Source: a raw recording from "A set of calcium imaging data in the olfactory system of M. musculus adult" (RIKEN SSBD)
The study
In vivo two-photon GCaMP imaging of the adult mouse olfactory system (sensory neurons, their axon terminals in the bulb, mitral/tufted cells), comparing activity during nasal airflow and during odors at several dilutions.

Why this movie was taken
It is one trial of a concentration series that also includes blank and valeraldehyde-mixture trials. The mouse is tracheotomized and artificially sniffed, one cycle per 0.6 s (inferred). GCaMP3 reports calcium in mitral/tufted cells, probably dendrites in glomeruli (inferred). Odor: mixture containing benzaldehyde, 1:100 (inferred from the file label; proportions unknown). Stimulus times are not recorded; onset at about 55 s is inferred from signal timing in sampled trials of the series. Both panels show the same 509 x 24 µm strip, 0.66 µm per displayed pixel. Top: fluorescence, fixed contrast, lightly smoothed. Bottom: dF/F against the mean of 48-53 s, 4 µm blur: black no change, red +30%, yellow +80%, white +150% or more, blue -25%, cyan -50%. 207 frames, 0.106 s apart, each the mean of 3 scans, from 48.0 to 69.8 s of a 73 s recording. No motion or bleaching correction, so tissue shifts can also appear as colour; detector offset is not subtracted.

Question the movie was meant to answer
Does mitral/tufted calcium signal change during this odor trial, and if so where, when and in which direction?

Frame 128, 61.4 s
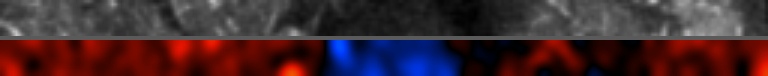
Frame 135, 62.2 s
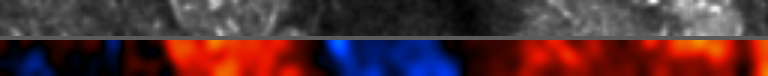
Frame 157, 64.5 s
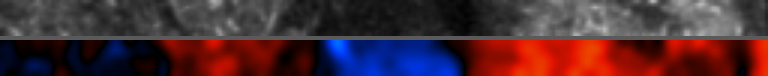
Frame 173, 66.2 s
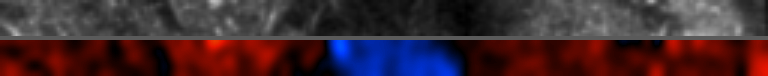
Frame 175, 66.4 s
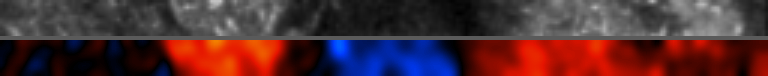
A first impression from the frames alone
A second excitation after the probable odor end, with a changed sniff phase. After running down to about 5% at 61.4 s, the patch recovers to crests of 42-48% at 62.8-64.0 s, then shrinks sniff by sniff to baseline. In its first excitation it lagged the first responder by about 0.1 s; now it crests with it or slightly ahead. A phase change is hard to get from the same input merely recovering. Possible causes are falling odor concentration releasing receptors or axons from block or depolarization, release from inhibition, or an offset-specific input. The notes report that concentrated valeraldehyde trials lack this rebound here, so it is not a generic offset effect.

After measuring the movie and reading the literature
A smell glomerulus fires again after odor ends
In one trial, a patch of the mouse smell centre that had fallen nearly silent during a strong odor became active again about a second after the odor probably ended, and its pulses then came earlier in each artificial sniff than they had during the odor.

First, what cannot be tested: this is one glomerulus in one benzaldehyde trial, with no stimulus or sniff trace, no sensory-axon imaging, and no repeat or weaker dose available. Cause is therefore inference.

The return itself is real. In the late glomerulus (B), mitral/tufted fluorescence reaches +224% at 57 s, falls to 7-9% by 61.5-62 s, and returns as sniff-locked crests of 75-85% at 62.8-64.0 s that reach baseline by about 69 s (about twice the movie's colour scale). The same glomerulus re-lights (map r = 0.86-0.91).

The earlier timing is also real. B lags the first responder A in 11 of 11 upstrokes before 61.2 s and leads in 11 of 12 afterwards, the last being zero. At similar brightness, the lag is +0.143 s on the falling limb and -0.072 s in the rebound; clipping, indicator decay and nonlinearity do not account for it. The other glomeruli are not perfect clocks: on a fixed clock B advances 0.19 s while R, A and L advance 0.09, 0.05 and 0.04 s. B's lead later fades because A goes on advancing.

The full pattern appears in B in none of three valeraldehyde trials and not in the blank. Yet some recovery after about 62 s occurs in 9 of 20 glomerulus-by-odor-trial pairs, including R in all four odor trials. So offset recovery is common here, and the reader's 'not a generic offset effect' is half right.

The likeliest account is that strong odor silences output and the silencing lifts as odor clears. S fits: it recovers after weaker valeraldehyde and not after the strongest. A fits once, but in Val 1:900 and in this trial it declines without recovering in mean. The account also fails to give the early phase, because weak valeraldehyde makes B later and larger responses are reported to start earlier (PMC12236928). Release from inhibition, or a mixture component with its own clearance, remains open.

Non-monotonic dose responses (PMC11908152) and post-odor responses (PMC13066794) are known in such glomeruli. What I did not find in print is one glomerulus answering both during and after an odor with an earlier sniff phase the second time. The probable source, Iwata et al. 2017, was not accessible and may plot the trace. Repeats with varied odor duration, measured concentration and sensory-axon imaging would decide.

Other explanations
1. Release from inhibition, or an OFF response, without residual odor: about 30%. For: OFF responses in mitral/tufted glomeruli are documented (PMC13066794); lifted inhibition could open an earlier firing window. Against: ON and OFF ensembles there are nearly mutually exclusive, whereas B does both; B's return is sniff-locked and fades slowly, which fits a lingering stimulus. Not excluded.
2. A mixture component that blocks B or drives it at another phase and clears at its own rate: about 20%. For: the odor is a mixture; antagonism is widespread (PMC7335155); it could explain why B does this only here. Against: recoveries also occur with the other mixture, in other glomeruli. No single-component trial exists.
3. Return of the airflow rhythm: under 3%. Rebound modulation 23% vs 4.7% at baseline, lag -0.072 vs +0.071 s.
4. Acquisition or processing artefact: about 2%. Drift at most 1.9 px in x and 0.15 px in y, gradual; no duplicate frames; S does not rebound. Clipping affects 2% of B pixels at the first peak, none in the rebound, and excluding those pixels leaves the phases unchanged. Decay correction with tau 0.2-0.8 s and power transforms 0.5-2 keep +0.067 and about -0.073 s.

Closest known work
Nearest: PMC13066794 (opened passages): post-odor responses in mitral/tufted glomeruli of awake mice after 5 s odors. Same: glomerular activity after offset, release of inhibition proposed. Differs: ON and OFF ensembles nearly mutually exclusive, single odors at fixed concentration, mixtures and concentration listed as untested; no sniff-phase result in the passages read. Left as new: one glomerulus active both during and after, with an earlier phase the second time.
PMC11908152 (opened): nearly half of mitral/tufted glomeruli rise then fall with dose. Differs: separate doses; no washout return or phase in passages read.
PMC7198493 (opened): depolarization-induced silencing of sensory neurons under cAMP overload, mainly OMP knockouts; a candidate mechanism only.
PMC6397952 (opened): single mitral/tufted cells selective for concentration decrements; read out by spike count per sniff.
PMC7335155 (opened): antagonism in sensory neurons; no offset result found with my terms.
PMC12236928 (opened): larger glomerular responses start earlier; B's rebound is weaker yet earlier.
PMC4672005 (opened): concentration and adaptation alter mitral/tufted timing similarly.
PMC3578271 (abstract only): juxtaglomerular offset responses.

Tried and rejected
Rejected as causes of the return or shift: drift; duplicate frames; clipping, indicator decay and compressive nonlinearity; slope bias on crests, by two detrending orders and upstroke times; another patch or only a few threads; airflow rhythm. Frame averaging of 3 scans (0.106 s) blurs all glomeruli alike and cannot reverse B against A in the same frames, though row-scan timing within a frame was not checked; excerpting (48-69.8 s) covers the baseline and the whole return. Control strips chosen next to active glomeruli carried their spill and are weak controls (the strip at x=655 rises from 26 to 37% with the rebound, that at x=305 does not).
Narrowed on rechecking: 'only B moves' (R, A and L also advance, by 0.09, 0.05 and 0.04 s); 'non-overlapping sets of nine' replaced by all 23 upstrokes; 'the lead fades because B returns' (A advances instead). Three noisy crests near onset and in the gap (55.09 s -0.27; 61.64 s -0.13; 61.86 s +0.09) do not follow the pattern.
Not possible: file 36.

